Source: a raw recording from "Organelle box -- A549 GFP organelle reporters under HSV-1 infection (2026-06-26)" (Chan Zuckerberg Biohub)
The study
Live A549 human lung adenocarcinoma cells, each well carrying one GFP-tagged organelle marker, were left uninfected or given mCherry-tagged herpes simplex virus 1 (MOI 3) and filmed on a spinning-disk confocal. With this marker there are 9 uninfected fields (well A1) and 32 infected fields (wells B1, C1).

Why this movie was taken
It is one uninfected control field, well A1, for comparison with infected wells; it was not chosen for what it shows and may be uneventful. Four panels show the same field: top left, GFP-NPM1 (nucleolus marker), maximum projection that may miss part of the cells' depth; top right, label-free phase, one plane; bottom left, the virus's mCherry channel, one plane; bottom right, Hoechst (DNA), one plane. 0.352 µm per pixel. Seven frames, at 0, 3, 6, 9, 12, 15 and 18 h after virus was added to the infected wells. Cells can move, divide or detach unseen between frames. Fluorescence is shown at gamma 0.7 with fixed contrast; the brightest parts can saturate. Bleaching, drift and focus are not corrected. Fields of one well may overlap.

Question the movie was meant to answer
Without virus, do the NPM1 signal, nuclei, cell shape and cell number change over 18 h, and how?

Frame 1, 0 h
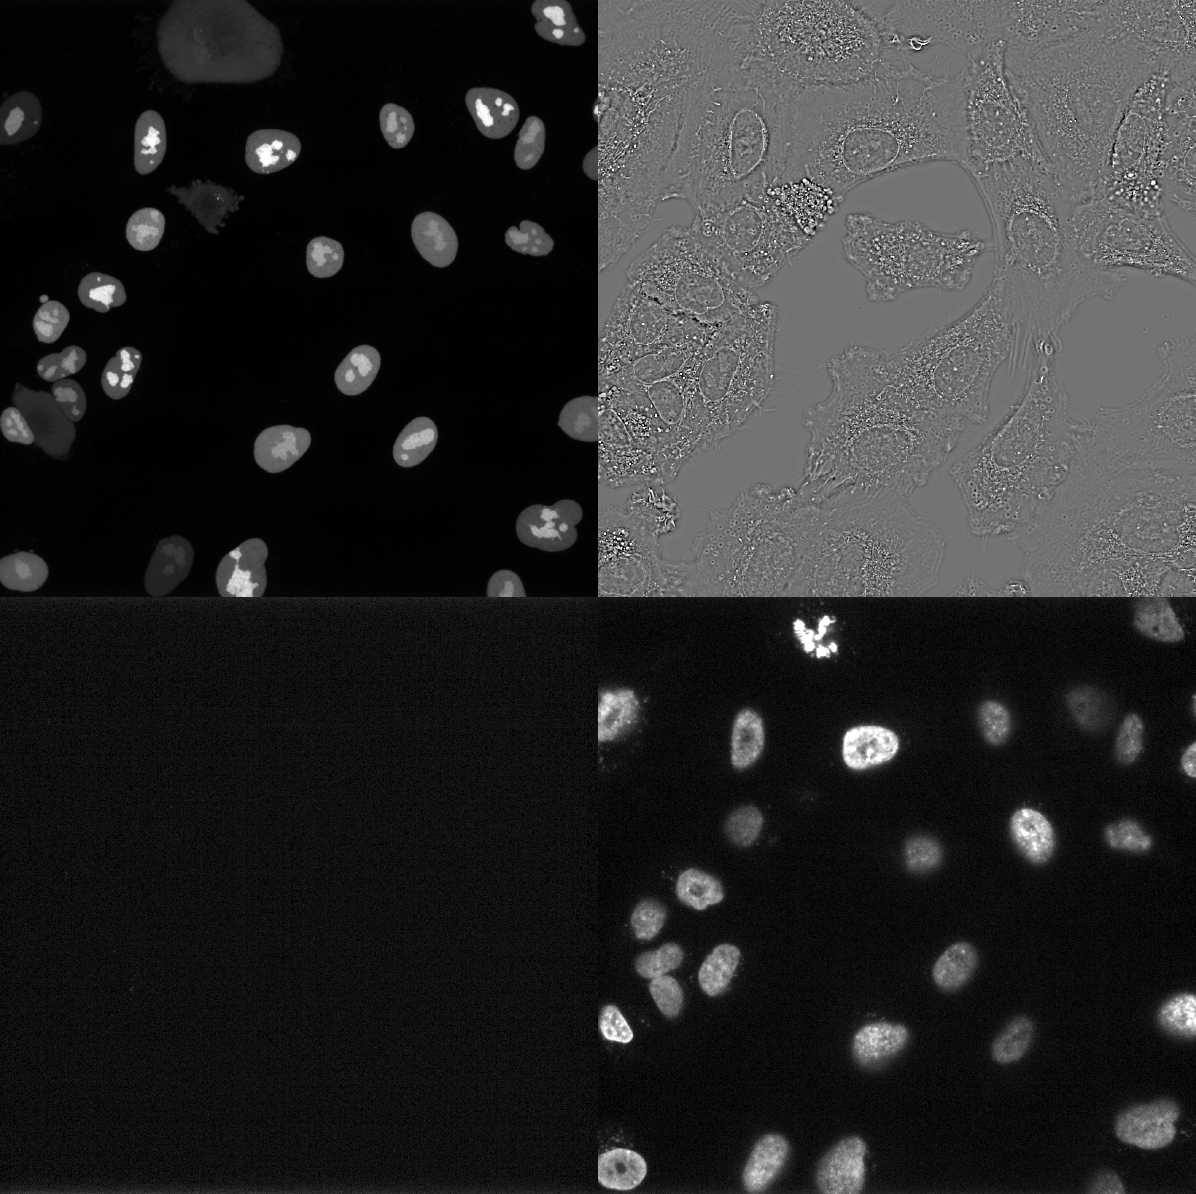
These A549 cells carry GFP-tagged NPM1, an abundant protein of the nucleolus's outer, granular region, where ribosomal subunits are assembled. NPM1 helps hold this condensate together through weak contacts with RNA and proteins, and it exchanges with a nucleoplasmic pool. In other work, its distribution shifts when rRNA synthesis is blocked, under stress, or in mitosis. Herpesvirus infection also remodels nucleoli [PMC3019417], so this uninfected field tests what 18 h of culture and imaging do alone.

At the start, most cells are in interphase with active-looking nucleoli: NPM1 fills one to several irregular bodies per nucleus, over a weaker nucleoplasmic pool. Its level varies widely between cells, probably reflecting uneven expression of the tagged protein. Some nuclei are lobed, and one on the left has a small satellite that may be a micronucleus.

One cell at the top edge, about 45 µm across, is in mitosis: its DNA is condensed into bright clumps and NPM1 is spread through the whole cell, as expected once the nuclear envelope breaks down. The scattered chromosomes suggest prometaphase or a disordered division. Two other cells hold diffuse NPM1 with almost no DNA in this plane: a shrunken, granular, spiky one, and a spread one among the crowded nuclei at the left. Either may be dying or lack a nucleus. The cells leave about a seventh of the surface open to move and divide into, and no viral mCherry is detectable.

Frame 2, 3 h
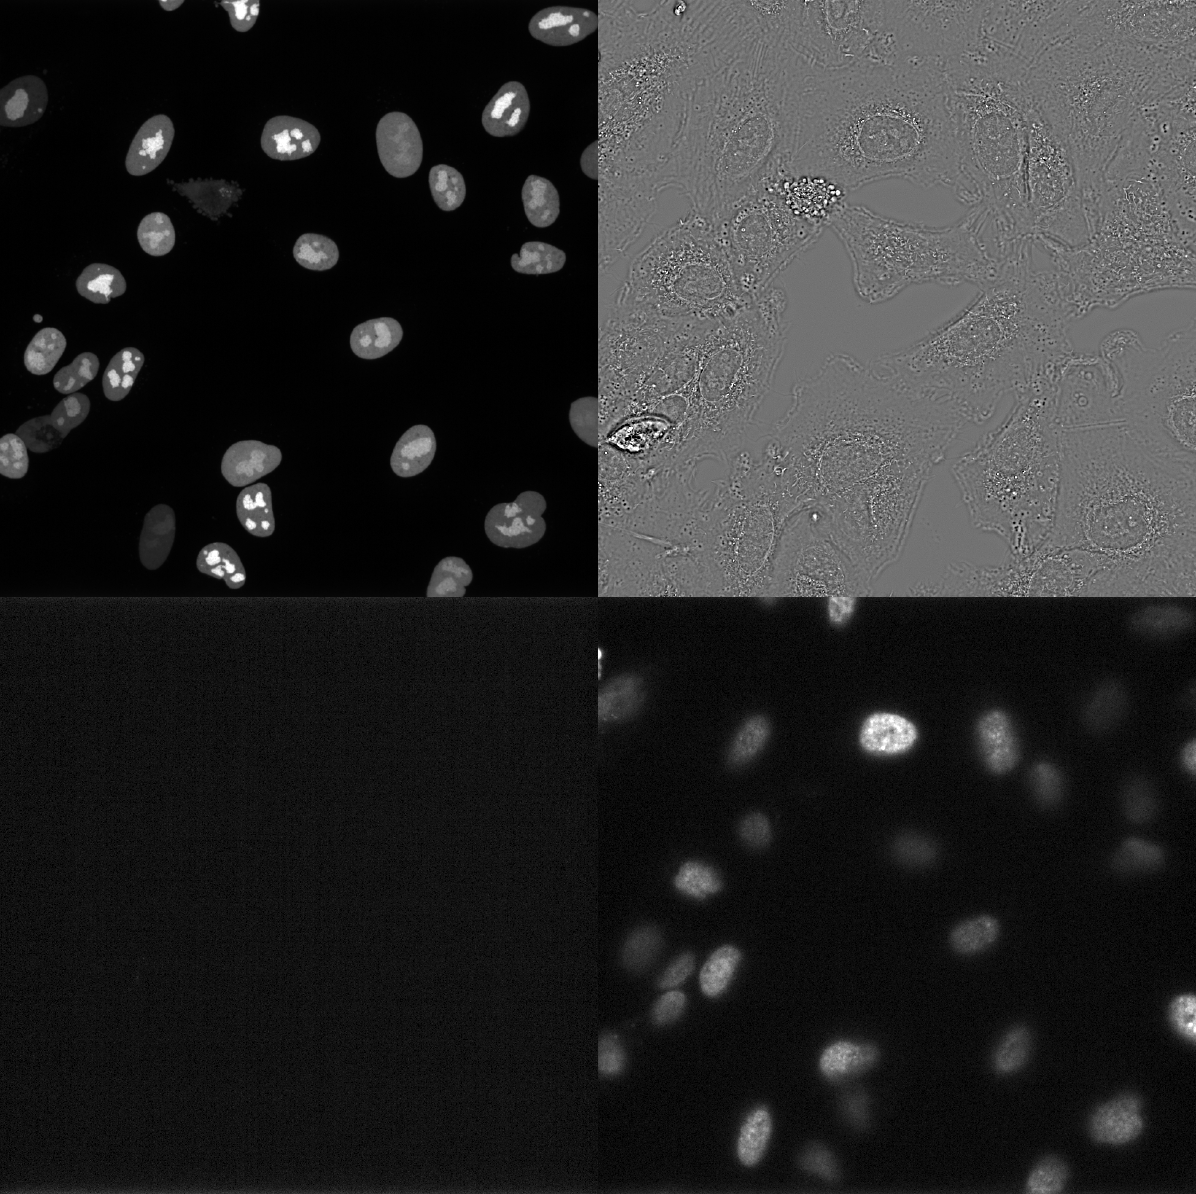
Without virus, the cells are cycling and moving, and NPM1 leaves and returns to nucleoli with division. The mitotic cell at the top edge is gone, and two nuclei lie there, one with bright nucleoli and one mostly out of view, probably its daughters. Near the bottom edge, the bright, lobed nucleus has been replaced by two smaller ones with similarly high NPM1, most likely a division completed between frames. If so, nucleolar assembly, which normally follows renewed rRNA transcription, resumed within three hours.

Other nuclei keep their nucleolar pattern while they move and turn. Cells spread into the gap, and the isolated central cell now touches its neighbours. The micronucleus candidate has separated from the main nucleus, so it is a distinct body, though no DNA is resolved in it in this plane.

At the left, the other cell with diffuse NPM1 and no clear DNA has shrunk and become refractile, and its NPM1 has weakened, suggesting death, although rounding for mitosis cannot be excluded. The spiky cell has hardly changed and is probably a dead remnant. Viral mCherry remains undetectable.

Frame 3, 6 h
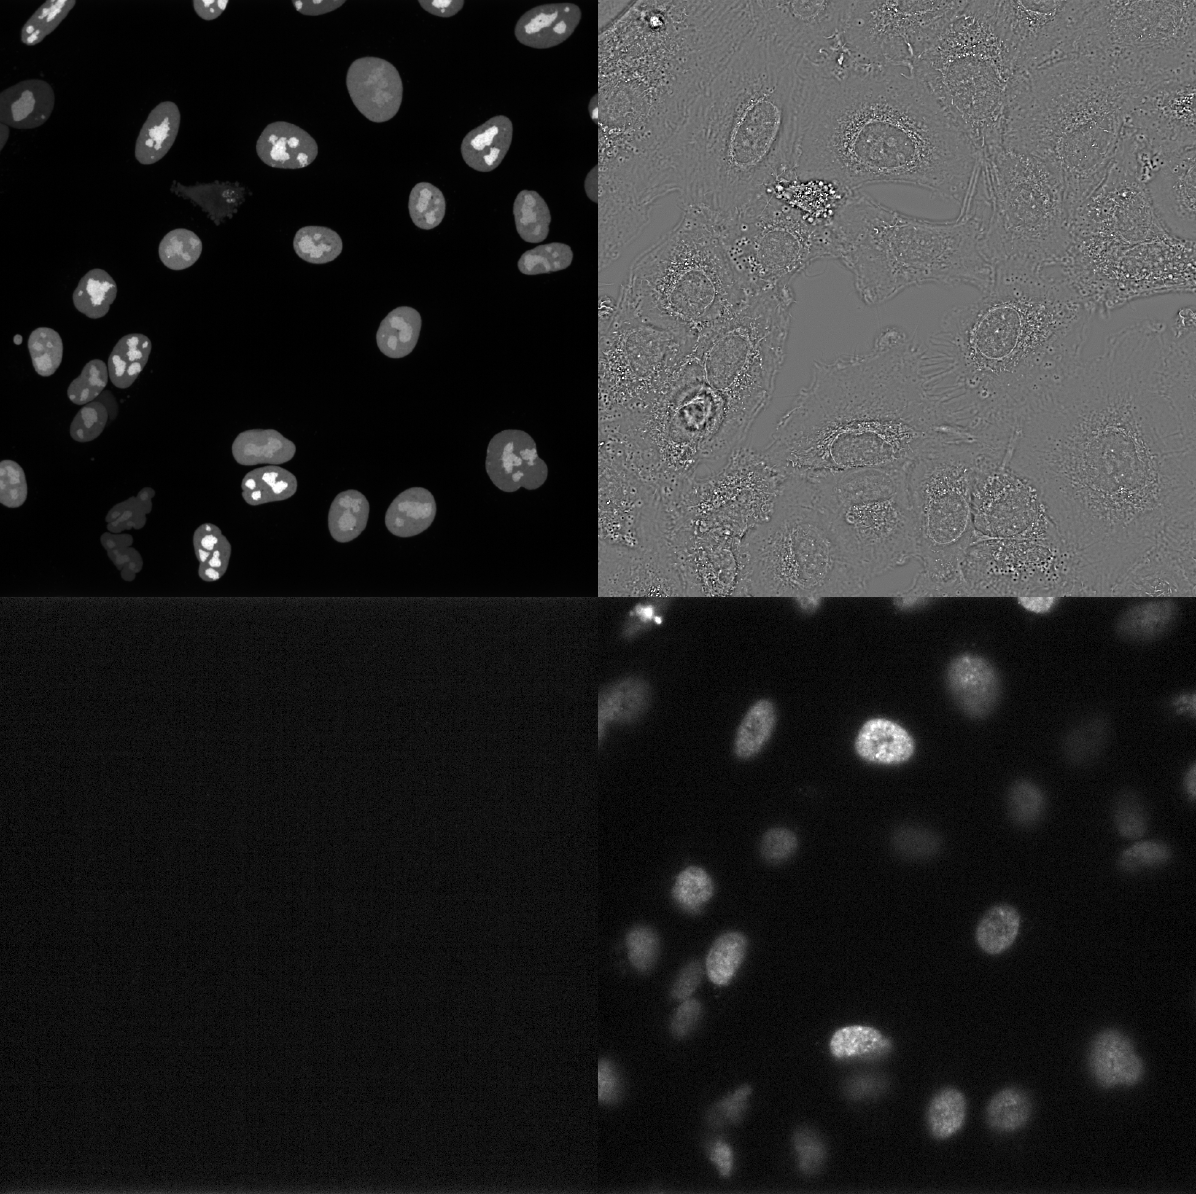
Another cell has probably divided, this time one with little GFP-NPM1. The dim oval nucleus at lower left, whose nucleoli were barely distinguishable at 3 h, has been replaced by a pair of small, lobed nuclei of similar low brightness, now with faint nucleolar bodies. The lobing fits early G1, when envelopes have re-formed around chromosomes that have not yet spread out, although unequal segregation is possible. The bright pair inferred as daughters at 3 h keep strong nucleoli, and the bodies have barely merged: one nucleus still has five, and the other has lost only a tiny fragment.

The refractile cell at the left is more compact, still without condensed chromosomes or two new nuclei. Its diffuse NPM1 has dropped to roughly 60% of the 0 h level, which rounding alone should not cause, so death is now likelier than mitosis; it overlaps its neighbours. Very bright DNA fragments near the top-left corner are probably apoptotic debris.

Elsewhere nuclei move and change outline but keep nucleolar NPM1. Migration reshapes the central gap without closing it. Viral mCherry stays undetectable.

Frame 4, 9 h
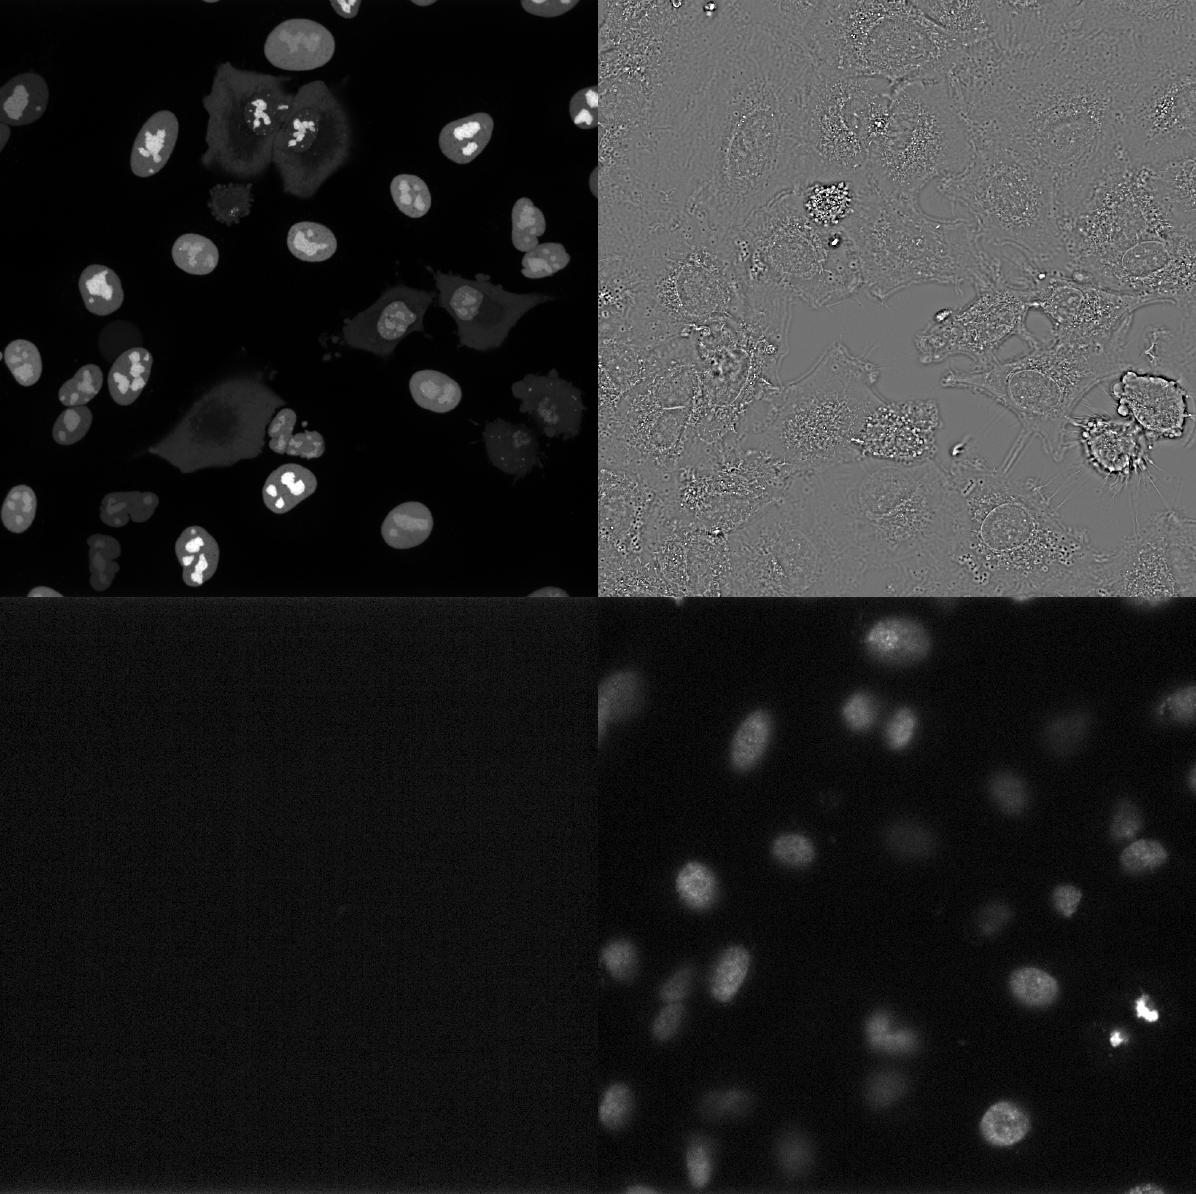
The cells have gone through a burst of divisions, caught at different stages of NPM1 recycling. Below the central gap at right, two rounded neighbours hold very compact DNA where the large lobed nucleus was. Their NPM1 is not only diffuse: it is nearly twice as strong over the DNA as in the cytoplasm, with small cytoplasmic foci. In other cells NPM1 joins a coat of nucleolar proteins around mitotic chromosomes [PMC4032110], so this favours late mitosis, though apoptosis is not excluded. Two other pairs look like early G1 sisters: NPM1 is already back in nucleoli while some remains cytoplasmic, suggesting unfinished import. The upper pair replaces a nucleus with bright nucleoli and Hoechst; the mother of the pair beside the gap is uncertain.

A fourth division probably missegregated. Two small lobed nuclei and a fragment crowd together where one nucleus lay, beside a spread cell with diffuse NPM1 and no detectable DNA. That cell holds about as much NPM1 signal as the crowded nuclei together, so it is probably an anucleate daughter that inherited its share with no nucleus to import it.

The earlier DNA-poor cells differ: the spiky one keeps its NPM1, so it may be anucleate, while the refractile one has faded to about a third and is probably dying. The lower of the bright sisters formed by 3 h has merged two nucleoli. The dim pair's persistent lobing now favours abnormal segregation over transient early G1 shape. Viral mCherry remains undetectable, so none of this requires infection.

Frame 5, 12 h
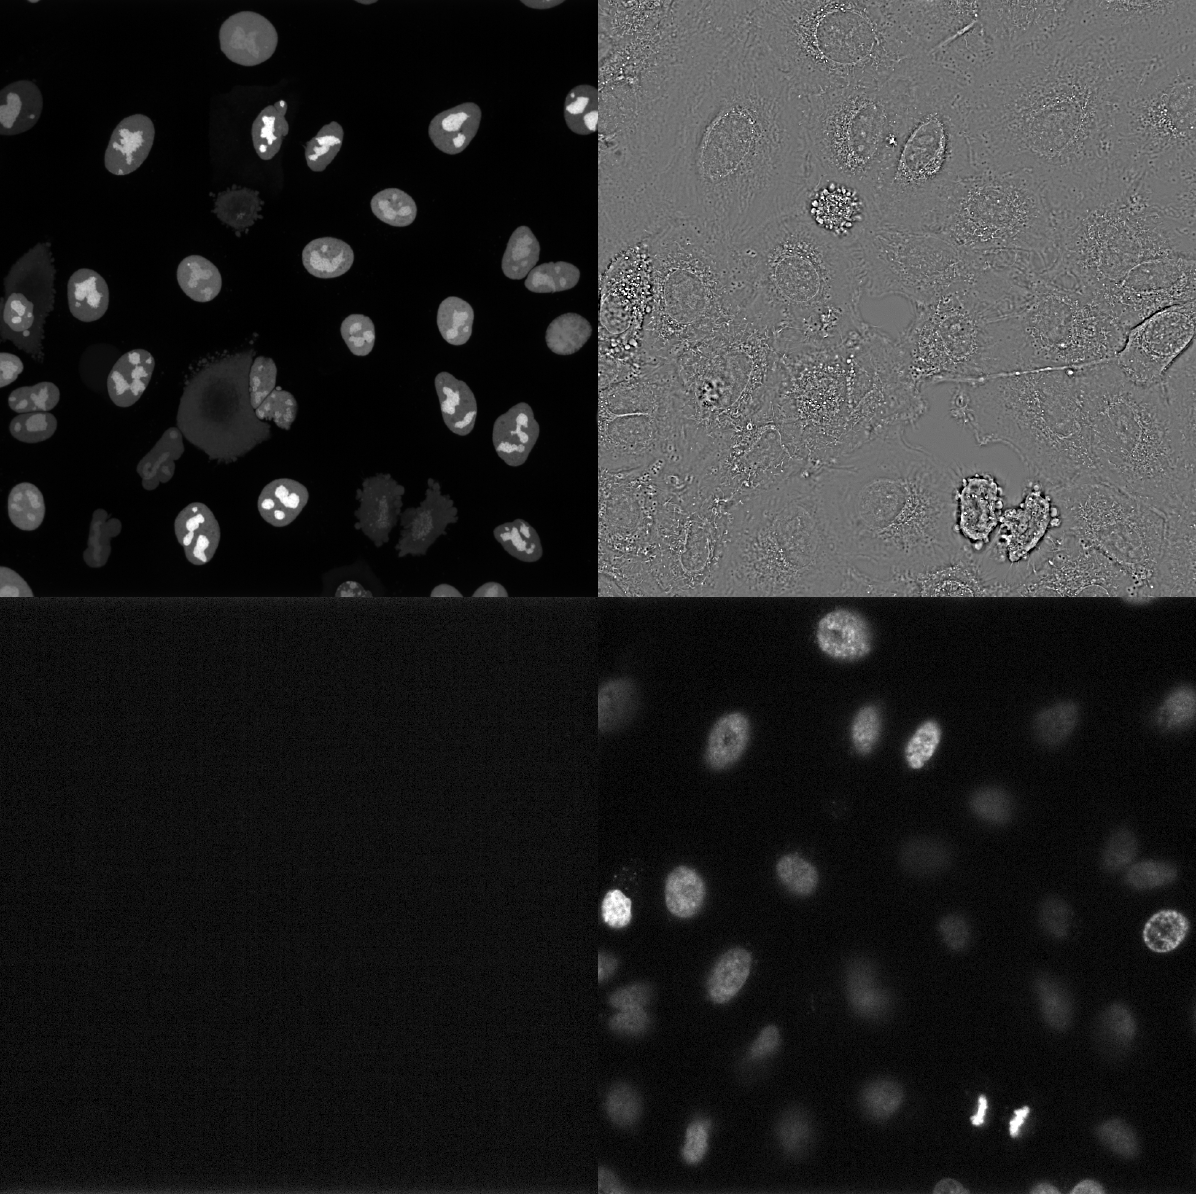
The uninfected population keeps dividing, and NPM1 marks both the entry to and exit from mitosis. Near the lower edge, the large nucleus that had a pale nucleolar band and bright DNA at 9 h is now two compact chromosome plates in adjacent blebbed cells, fitting late anaphase or telophase. NPM1 fills these cells but is about 1.7 times stronger over the chromosomes, probably in the layer of nucleolar proteins that coats them. At the right edge, another nucleus has lost distinct nucleoli while its chromatin has become coarse, suggesting prophase. Its thin trailing fibre suggests it came from the gap. The top nucleus, with pale nucleoli and textured DNA, could be close behind, but its nucleolar contrast has been equally low since 0 h, so NPM1 itself shows no change there.

The earlier early-G1 pairs have largely cleared cytoplasmic NPM1 and retain strong nucleoli, consistent with completed import. Two nucleolated nuclei near the former compact-DNA pair favour mitosis over apoptosis there. Cells at the left and bottom edges still hold cytoplasmic NPM1, probably early G1. In one bright sister formed by 3 h, a second pair of nucleoli has merged, leaving two large bodies and a speck.

Migration and spreading have nearly closed the central gap. The presumed anucleate cell persists without recovering a nuclear signal, supporting that reading, while the dying cell at the left keeps fading. Viral mCherry remains undetectable.

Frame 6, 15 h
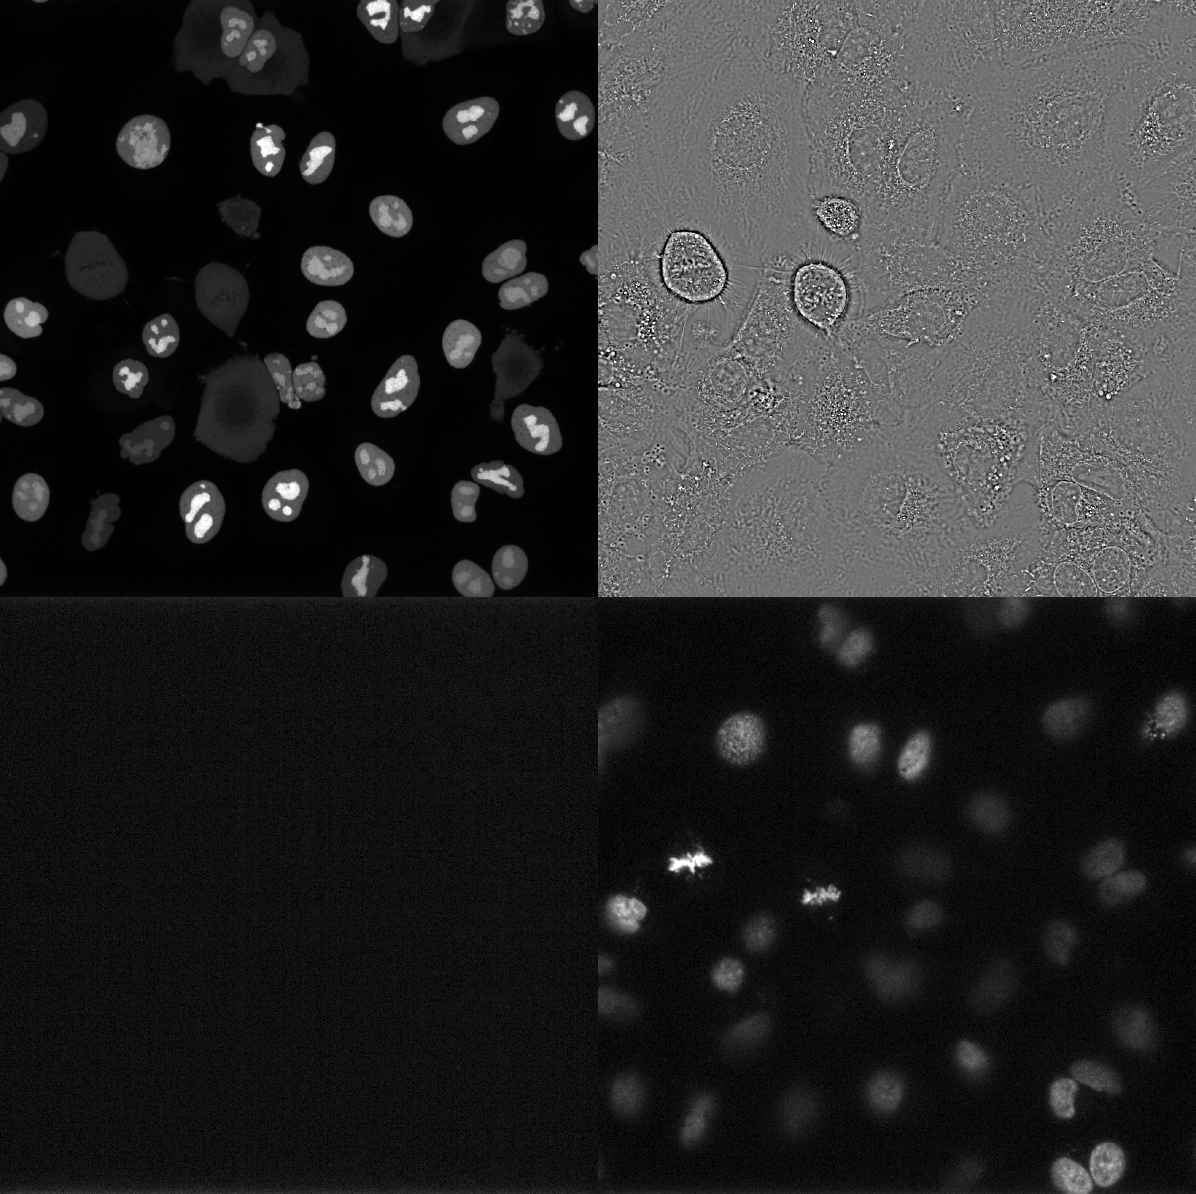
The uninfected cells keep cycling, and several now show consecutive steps of division. Two neighbours at the left that had nucleolated nuclei at 12 h are rounded, with ragged chromosome plates and stray chromosomes, fitting late prometaphase or metaphase. NPM1 fills their cytoplasm and is weaker along the plates, so the nucleoli have disassembled. Above them, a nucleus has rounded, its nucleoli have become patchy and its DNA grainy, probably prophase.

The top nucleus suspected of nearing mitosis has been replaced by two nuclei with re-formed nucleoli and some cytoplasmic NPM1, supporting that reading. Below the metaphase cells, a large nucleus has given way to two small, strongly nucleolated ones. The 12 h telophase pair probably became two of the moderately bright nuclei near the lower right.

The right-edge prophase nucleus is gone. A nearby cell has diffuse NPM1 but no clear DNA; missegregation is possible, but its origin is unseen. The large anucleate cell persists, and viral mCherry remains undetectable.

